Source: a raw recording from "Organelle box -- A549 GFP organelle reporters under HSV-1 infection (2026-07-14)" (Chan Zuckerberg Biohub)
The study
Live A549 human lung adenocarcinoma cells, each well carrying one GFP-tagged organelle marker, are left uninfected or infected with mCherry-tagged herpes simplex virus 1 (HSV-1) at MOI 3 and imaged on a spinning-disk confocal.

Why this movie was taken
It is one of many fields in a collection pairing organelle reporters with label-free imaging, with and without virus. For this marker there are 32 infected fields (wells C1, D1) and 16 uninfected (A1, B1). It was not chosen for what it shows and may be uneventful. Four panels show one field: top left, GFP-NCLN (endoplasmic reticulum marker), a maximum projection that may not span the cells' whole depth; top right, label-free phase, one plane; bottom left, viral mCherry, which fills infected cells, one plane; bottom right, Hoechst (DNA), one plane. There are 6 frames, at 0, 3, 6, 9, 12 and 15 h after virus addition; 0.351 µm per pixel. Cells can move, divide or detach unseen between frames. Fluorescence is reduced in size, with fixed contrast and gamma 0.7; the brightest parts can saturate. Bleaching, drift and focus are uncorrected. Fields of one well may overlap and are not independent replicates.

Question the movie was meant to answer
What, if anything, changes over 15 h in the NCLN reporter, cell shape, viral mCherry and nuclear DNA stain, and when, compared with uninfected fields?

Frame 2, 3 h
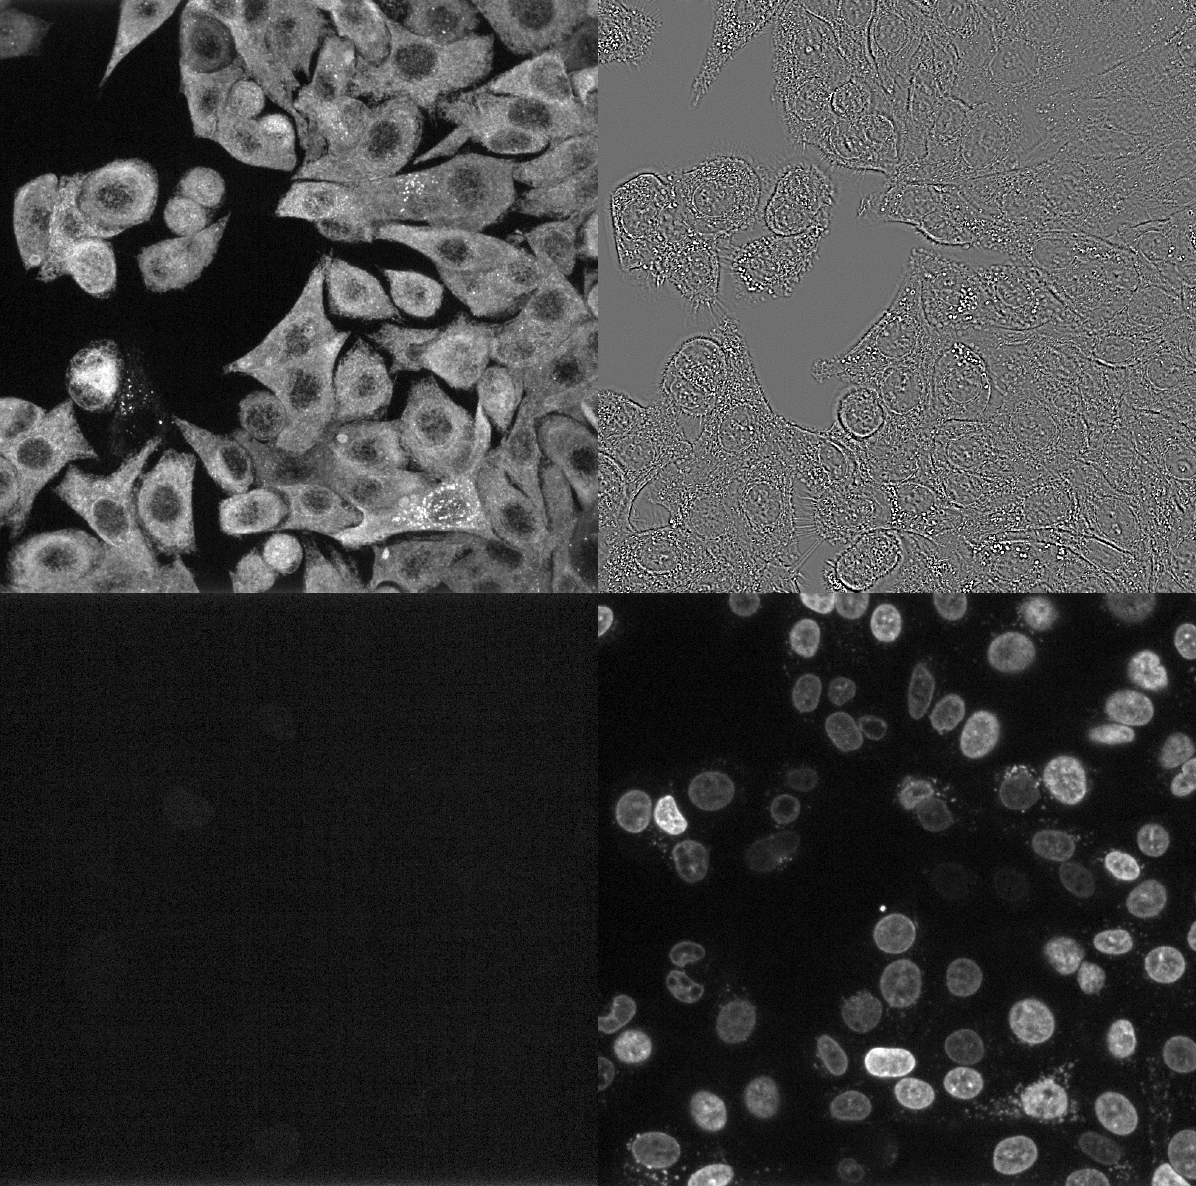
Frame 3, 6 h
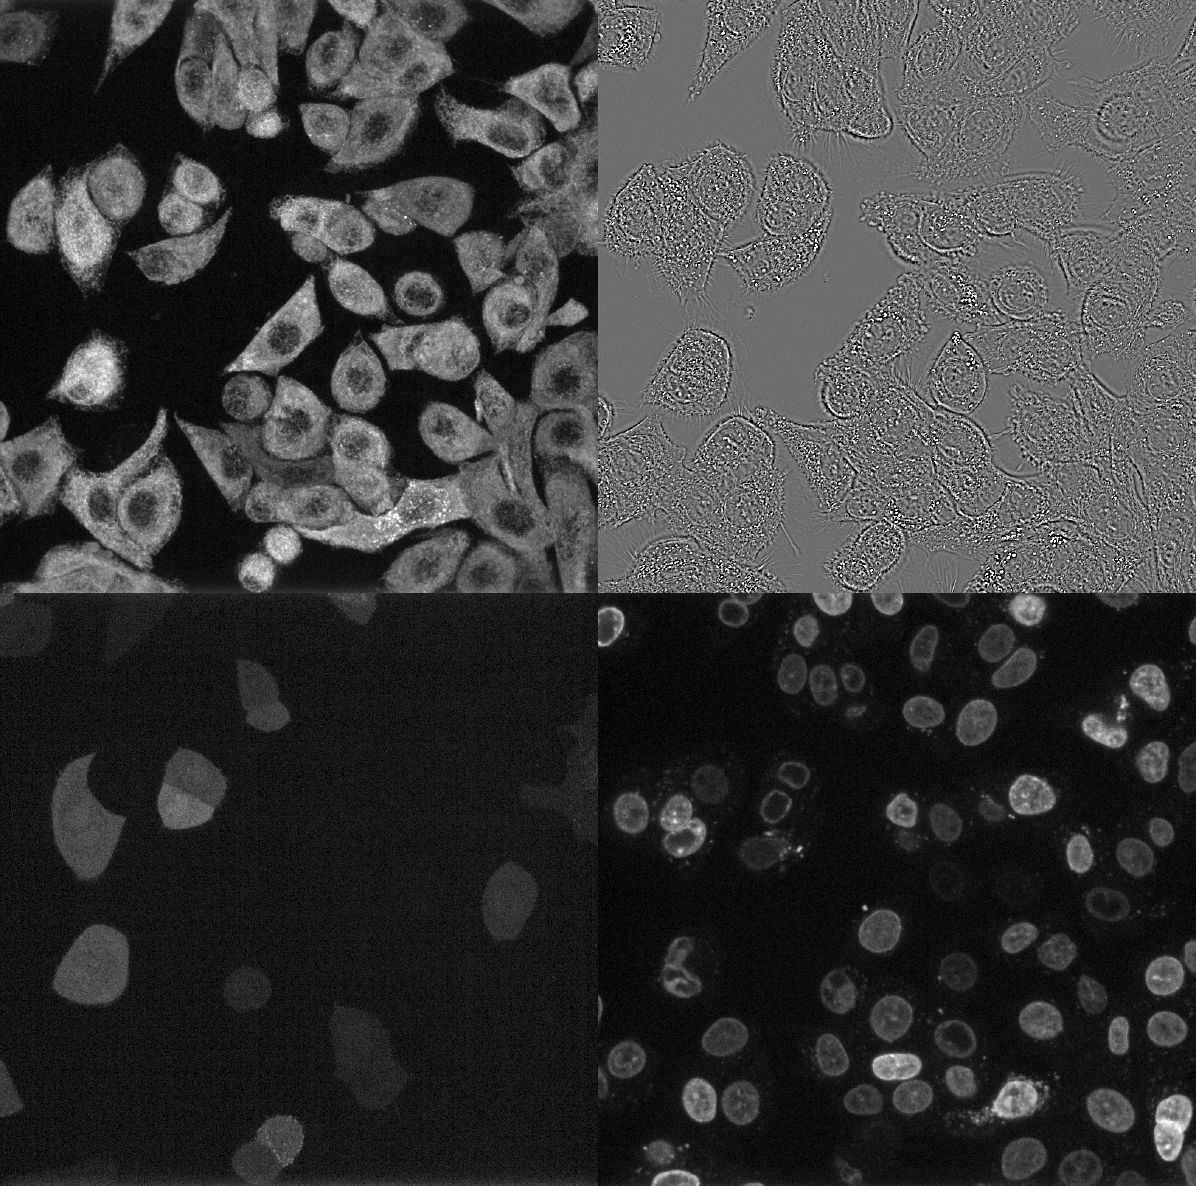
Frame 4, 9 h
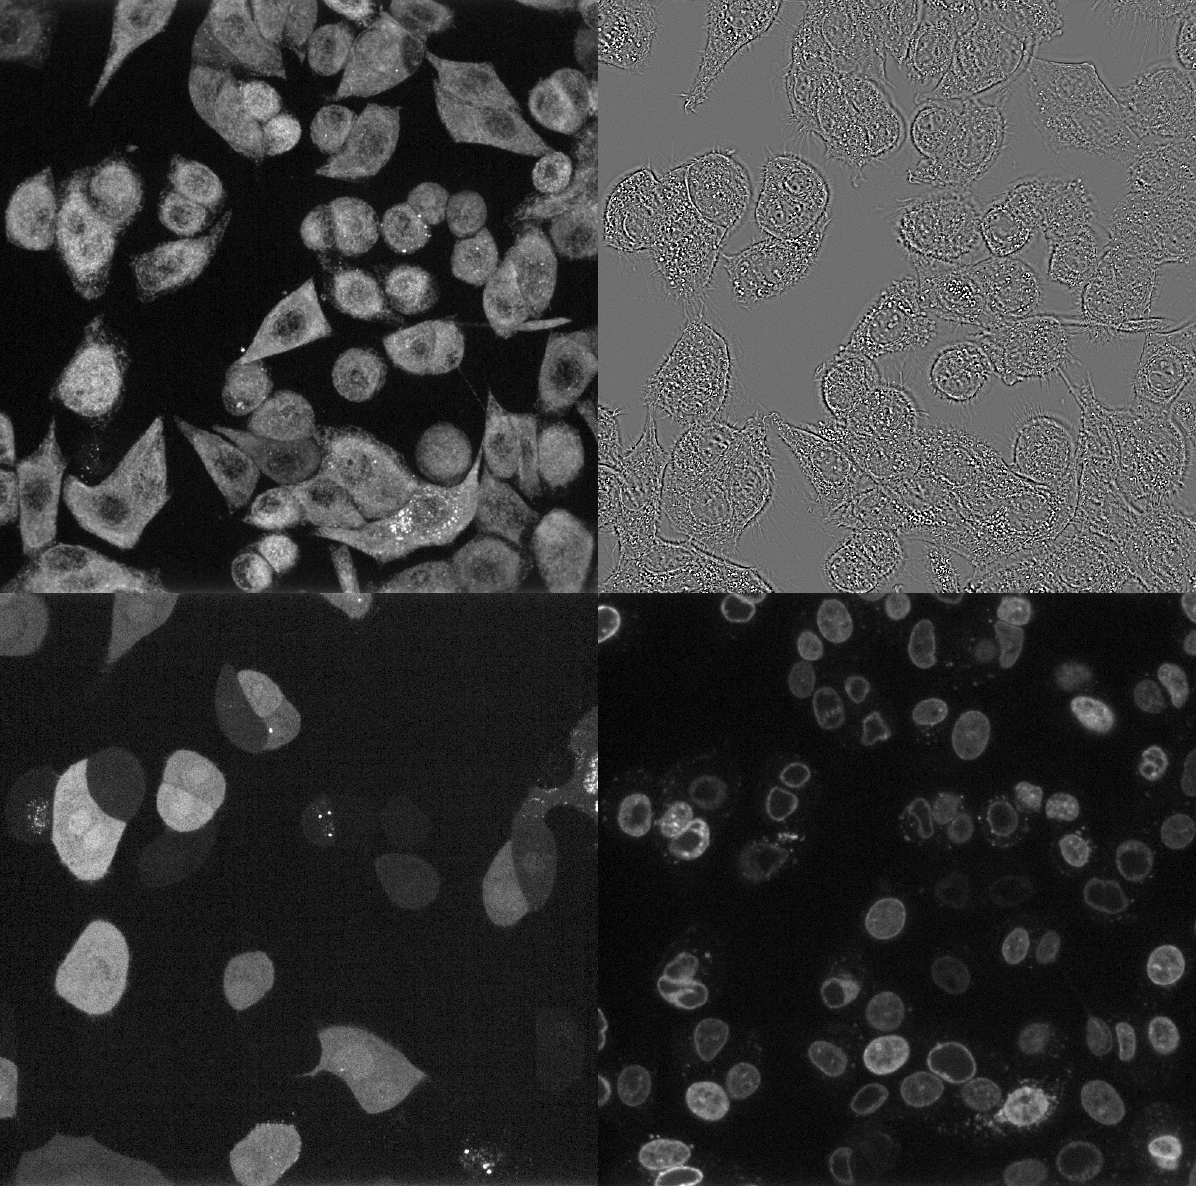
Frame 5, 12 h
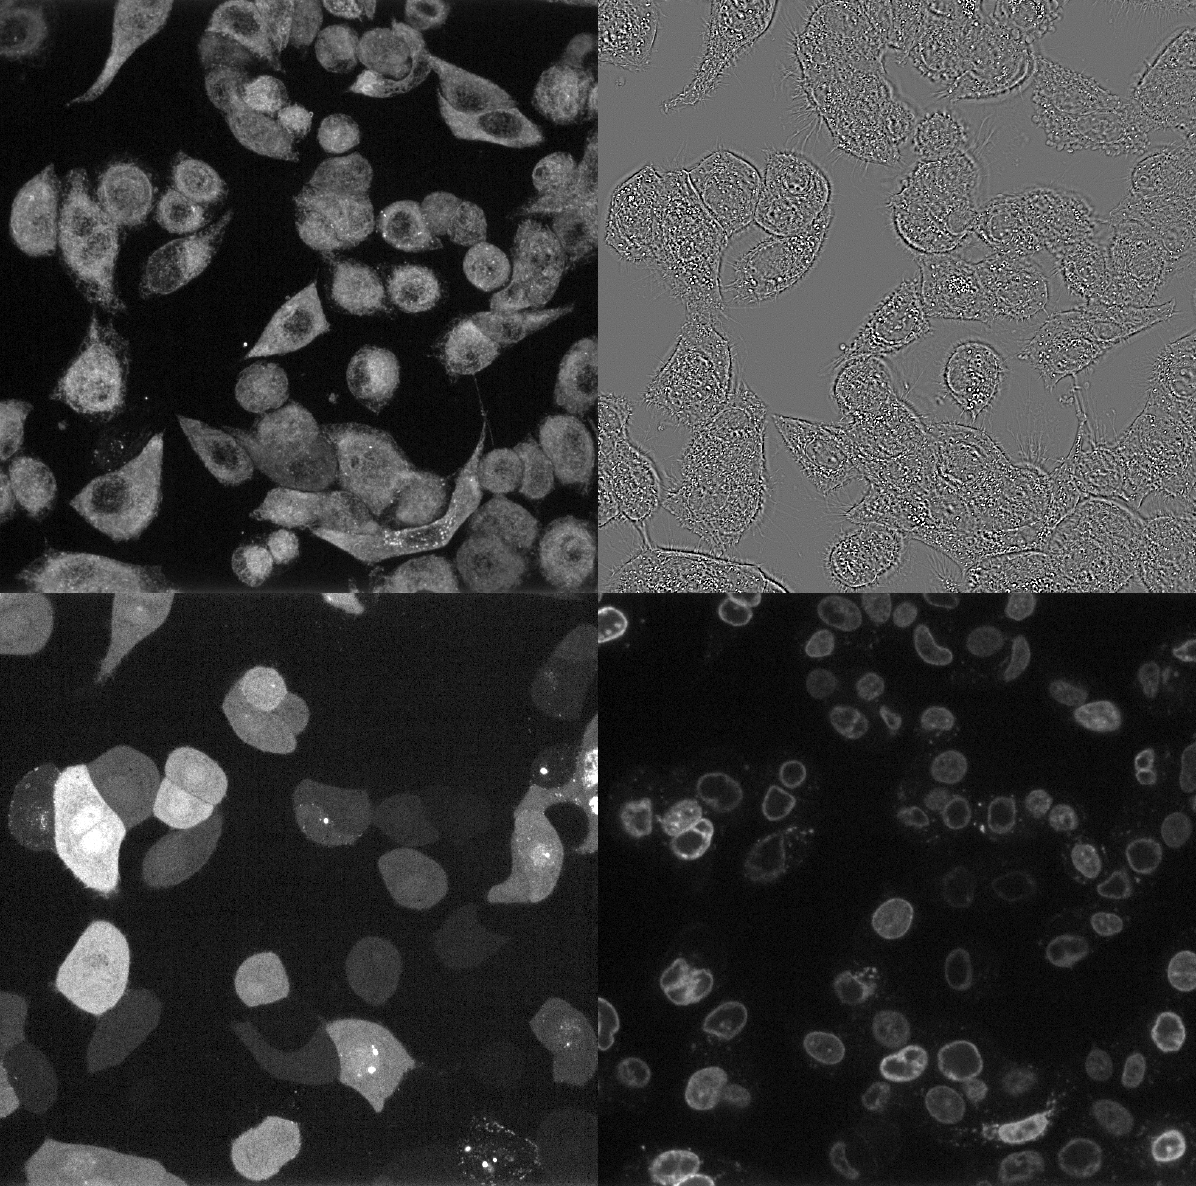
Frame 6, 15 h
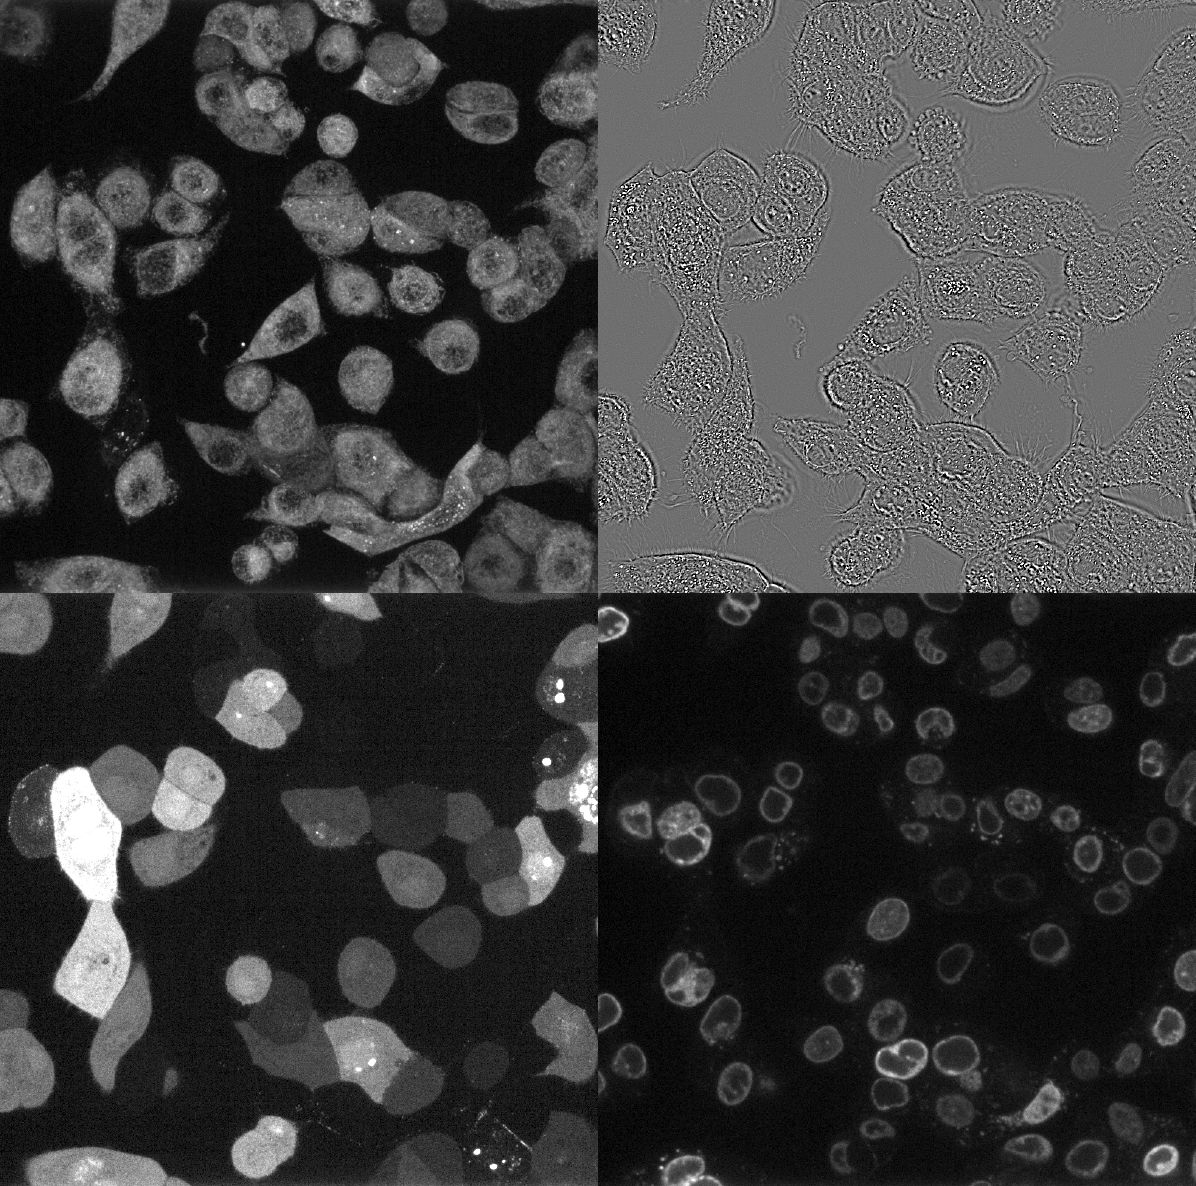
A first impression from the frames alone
One nucleus stays textured for about 9 h beside a hollow nucleus in a probably fused, mCherry-filled cytoplasm. Frames: from 6 h a hollow nucleus and a textured, brighter Hoechst nucleus share even mCherry and unbroken NCLN. The textured one still appears textured at 15 h, although mCherry is saturated and both nuclei were mCherry-rich at 12 h. Knowledge: replication compartments displace chromatin, and viral proteins can be imported from shared cytoplasm. Inference: chromatin displacement may need a viral genome inside that particular nucleus, so shared viral protein is not enough; or this nucleus resists replication. It is a natural heterokaryon test of how autonomous each nucleus is. The lower-cluster fusion offers a second, less clear case.

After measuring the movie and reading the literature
Twin nuclei, one infected cytoplasm, different chromatin fates
In three apparently fused herpes-infected bodies, one nucleus was hollowed out while a neighbouring nucleus kept normal-looking DNA for 6 to 9 hours (until filming ended), although both contained similar amounts of a viral reporter; in a fourth body the nuclei hollowed one after another.

First, what is missing. No membrane marker, full stack, viral DNA or ICP4/ICP8 stain exists here, so neither fusion nor the claim that displacement needs a viral genome in that nucleus can be tested. The one membrane test I tried did not discriminate.

As HSV-1 replicates, compartments push host chromatin to the nuclear rim (PMC6832731), giving ring-like Hoechst. Must two nuclei sharing an infected cytoplasm do this together?

In the index body, two separate cells at 3 h become one mCherry-filled body at 6 h. In all four later frames one nucleus is hollow (centre-to-rim 0.44 falling to 0.18) and its partner filled (0.72-0.93; uninfected median 0.79). Nuclear mCherry agrees within about 10% at 6 and 9 h, before saturation.

I then searched four infected movies for neighbouring nuclei with matched mCherry and no deep dip between them. Of 33 snapshots, about 17 distinct sets, 10 snapshots in 7 sets were discordant; 4 sets are clean by eye. Ten sets never were, so discordance is not the rule, and sets that hollowed earlier would be missed. D_1_15 has the best repeat: filled 0.83 and 0.78 beside hollow 0.19 and 0.22 at 9 and 12 h, visible still at 15 h, with mCherry as high in the filled nucleus. The main lower cluster is weaker, because its filled nucleus shrinks. C_1_1 has three nuclei that hollow one after another and all end hollow. So persistent cases number 3, all in well D1, and staggered cases 1, in C1. Uninfected movies have at most 1% hollow nuclei per frame.

Evidence against the strong reading matters. C_1_1 laggards convert, and D1 filming stops at 15 h, so a late nucleus looks like a resistant one. Wild-type HSV-1 rarely fuses cells (PMC5962101). A C_1_1 pair with an NCLN step had nearly equal mCherry, so equal mCherry does not prove fusion. If the cells are separate, this is ordinary cell-to-cell variation (PMC5671993, PMC6570482). The identity of each index nucleus before 6 h is uncertain.

Hoechst and mCherry are single planes, so projection or averaging cannot create the contrast, but the NCLN projection could hide a boundary. A grazing focal plane is unlikely across four frames and in the D_1_15 repeat, but not excluded.

What remains new is the contrast between nuclei in apparently shared cytoplasm, in four bodies. The record has no paper, and eight searches found no report of it. Stacks with a membrane marker, viral DNA FISH and ICP8 staining would decide between no genome, delayed onset and unfused cells.

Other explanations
1. Unfused apposed or overlapping infected cells with similar mCherry (about 25%). For: no stack; a C_1_1 pair with an NCLN step (160 v 311) had near-equal mCherry (273 v 278); the dip test gave 0.08-0.12 at a visible boundary and 0.03-0.11 along this body's flanks. Against: mCherry matched at 6 and 9 h, no NCLN step (433/424 at 9 h), while the adjacent pair steps 175 to 295 at 6 h; D_1_15 looks the same.
2. Textured nucleus infected but late or resistant, in fused cells or not (about 40%; overlaps other readings). For: C_1_1 laggards convert; viral onset varies between cells. Against: lag of 6-9 h at high reporter.
3. Focus (about 7% for the index; higher for the main lower cluster, whose textured nucleus shrinks from 1022 to 428 px between 9 and 12 h).
4. Processing. Hoechst and mCherry are single planes, so a GFP-type projection cannot create the Hoechst contrast, but the NCLN projection can hide a membrane or overlap. No averaging across frames. Gamma was inverted; saturation affects only 12-15 h mCherry. About 2%.
5. Which 3 h nucleus became the hollow one is uncertain: position and Hoechst brightness disagree.

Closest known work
Nearest opened: PMC6832731, HSV-1 compartments grow from 6 to 11.5 hpi as chromatin is displaced to the rim. Same: the hollow nucleus and its timing. Differs: the passages read do not compare nuclei of one cytoplasm. Left as new: neighbouring nuclei with matched reporter in apparently shared cytoplasm differing for 6-9 h.
PMC5962101 (opened): wild-type HSV-1 rarely fuses cells; syncytial mutants or salubrinal do. It counts nuclei in syncytia; passages read do not compare their chromatin. Its 'rarely' also cautions against assuming fusion, since this virus's syncytial status is unknown.
PMC5671993 (opened): onset of HSV-1 mCherry varies by more than 3 h between cells. PMC6570482 (opened): cell-to-cell variation and abortive infection. Both between cells, not within one body.
PMC5378911, PMC5473834, PMC5138200: abstracts only (marginalized chromatin; few genomes initiate expression).
Eight searches found no direct match; older or non-open polykaryocyte work may contain it.

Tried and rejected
Watershed of the index pair: areas swapped at 12 h. Membrane-dip profiles: failed to discriminate. Integrated Hoechst for identity 3 to 6 h: ambiguous. Automatic 'filled, mCherry >250' nuclei: 16 of 80 snapshots, mostly small, partly hollow or mis-segmented by eye, so persistent texture at high reporter looks uncommon, but this list missed the D_1_15 textured nucleus. My first overview also missed D_1_15; the pair search found it. At 15 h two bright nuclei scored >0.8 in main and C_1_1: the main one is the crowded multi-hollow lower-left body (also a check, item 5); the C_1_1 one was not inspected. The C_1_1 bottom body was rejected as fused because NCLN steps. Post hoc thresholds and eye sorting make 4 of 17 descriptive, not a rate.

